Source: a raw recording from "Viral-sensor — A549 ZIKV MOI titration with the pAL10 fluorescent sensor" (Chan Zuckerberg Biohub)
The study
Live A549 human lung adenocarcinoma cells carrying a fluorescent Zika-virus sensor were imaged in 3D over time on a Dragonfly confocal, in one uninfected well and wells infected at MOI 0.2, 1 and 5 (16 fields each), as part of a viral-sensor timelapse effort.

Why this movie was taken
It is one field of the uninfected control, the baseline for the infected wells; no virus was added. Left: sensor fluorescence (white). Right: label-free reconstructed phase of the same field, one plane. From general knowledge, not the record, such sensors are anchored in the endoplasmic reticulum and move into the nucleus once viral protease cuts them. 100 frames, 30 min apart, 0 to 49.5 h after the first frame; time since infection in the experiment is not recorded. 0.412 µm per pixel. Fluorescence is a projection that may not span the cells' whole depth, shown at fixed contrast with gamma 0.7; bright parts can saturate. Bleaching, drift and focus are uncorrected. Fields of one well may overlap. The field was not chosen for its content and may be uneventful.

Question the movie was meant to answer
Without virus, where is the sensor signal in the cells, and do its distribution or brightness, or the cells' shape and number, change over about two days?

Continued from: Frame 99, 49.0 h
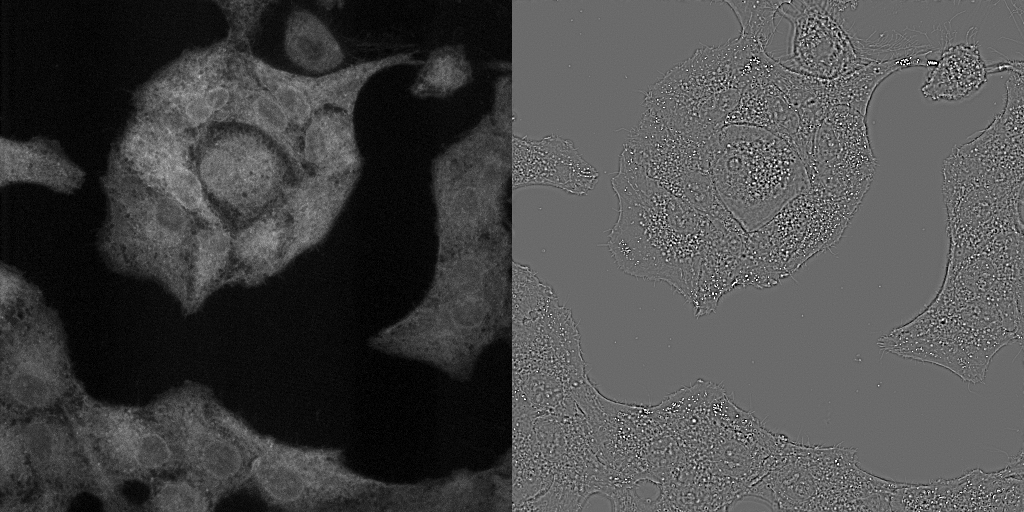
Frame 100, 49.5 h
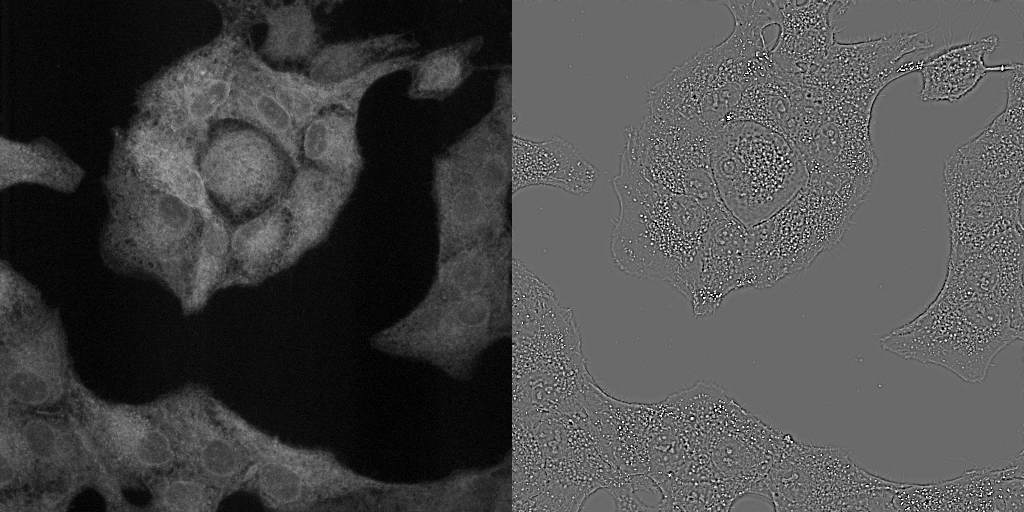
The movie ends with the uninfected cells still carrying sensor on the ER and no lasting nuclear signal. Over this half hour, most nuclei across the island and lower group become sharper, dimmer discs inside bright rims. So many cells changing together suggests a small focus shift, which may also explain some blurring I earlier put down to overlying ER.

The lower right daughter's new pair again shows two faint nuclear outlines, as expected while the envelope and ER settle after mitosis. One of the migrant's daughters has a clearly dark, rimmed nucleus; its sister's stays indistinct. The central cell's nucleus is masked in the sensor signal but visible in phase.

The upper-right cells re-spread: the compact nucleated one gives way to a broad granular cell and an elongated neighbour, perhaps by division or crowding in from above. The granular body on the strand also pushes out corners, making death less likely.

Over two days, cell number and shape changed greatly and brightness modestly, but distribution did not.

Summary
These A549 cells carry a sensor probably tethered to the ER, so without viral protease it should stay outside the nucleus; a published flavivirus sensor of this design behaves that way (PMC9640912). At 0 h it forms a cytoplasmic mesh and rims nuclei that are darker inside. Over 49.5 h the cells crawl, swap neighbours, pull across gaps with concave edges and proliferate, and this pattern persists.

Mitosis tests it hardest. In the central island, cells divide around 7, 13, 34, 40, 43 and 47.5 h. Each rounds or compacts and re-spreads within hours, and nuclear rims return in at least one daughter of every pair, usually within 0.5 to 3 h. This fits ER membrane rebuilding the nuclear envelope and taking the sensor with it. The lower group divides clearly around 23 h and probably again at 47.5 h. The right-hand column (18.5 and 22 h), the upper-right cells (14.5 h) and the lower-left cells (46 h) also show mitosis-like figures.

The island grows from three cells to ten through division and the arrival of one migrant. One founder becomes enclosed by its neighbours by 27 h and does not visibly divide. Typical signal within cells falls by about 30% while the area they cover more than doubles.

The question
The movie answers this clearly for distribution and shape, and partly for number and brightness. The sensor remains cytoplasmic, ER-like and around nuclei at 0, 15.5, 24.5, 36 and 49.5 h, with no lasting nuclear signal; clear interphase nuclei are usually about 60-90% as bright as the cytoplasm around them. Nuclei blur briefly after division, or when ER overlies them or focus shifts. The enclosed cell's nucleus is often unreadable, so weak cleavage there cannot be excluded. Cell shapes change continually, and numbers rise clearly in the island; elsewhere cells cross the field edge. The dimming is not particular to these cells, since another uninfected field of the well dims by about 40%; it fits spreading, bleaching or focus, and it is not matched by any nuclear gain. That second field likewise shows no bright nuclei in the frames sampled, whereas in an MOI 5 field of the same experiment many nuclei fill with sensor several times brighter than their surroundings by 24 h. The stable baseline is therefore not a sensor unable to move. One uninfected field cannot show how often rare false signals occur.

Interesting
1. The enclosed founder stays undivided for 49.5 h while its neighbours divide, and by 49.5 h it is a compact, granule-rich dome ringed by them. It could be crowded, cell-cycle arrested, senescent or at an early stage of cell-in-cell invasion. The enclosure is clear, but its cause is not. A cell-cycle reporter, DNA dye, senescence staining and full-depth membrane imaging would separate these.

2. Cycle timing differs even between sisters. The two daughters of the first division divide about 27 and 33 h after birth; one daughter of the second divides after about 34 h and its sister has not visibly divided after 36 h. I am fairly sure of these lineages. All are longer than the 19 h population doubling time reported for A549 controls elsewhere (PMC6039982). Variable G1 length, crowding, sensor expression or imaging light could contribute. Nuclear-marker tracking across many fields, with and without frequent illumination, would test it.

3. Newborn daughters often lack a clearly dark nucleus, from under an hour to a few hours. Packed ER is the likeliest reason, but some sensor trapped during envelope re-formation is possible. It could be mistaken for early, weak cleavage in infected wells, though not for the intense filling seen later there. Optical sections with a DNA marker, plus an uncleavable sensor, would decide.

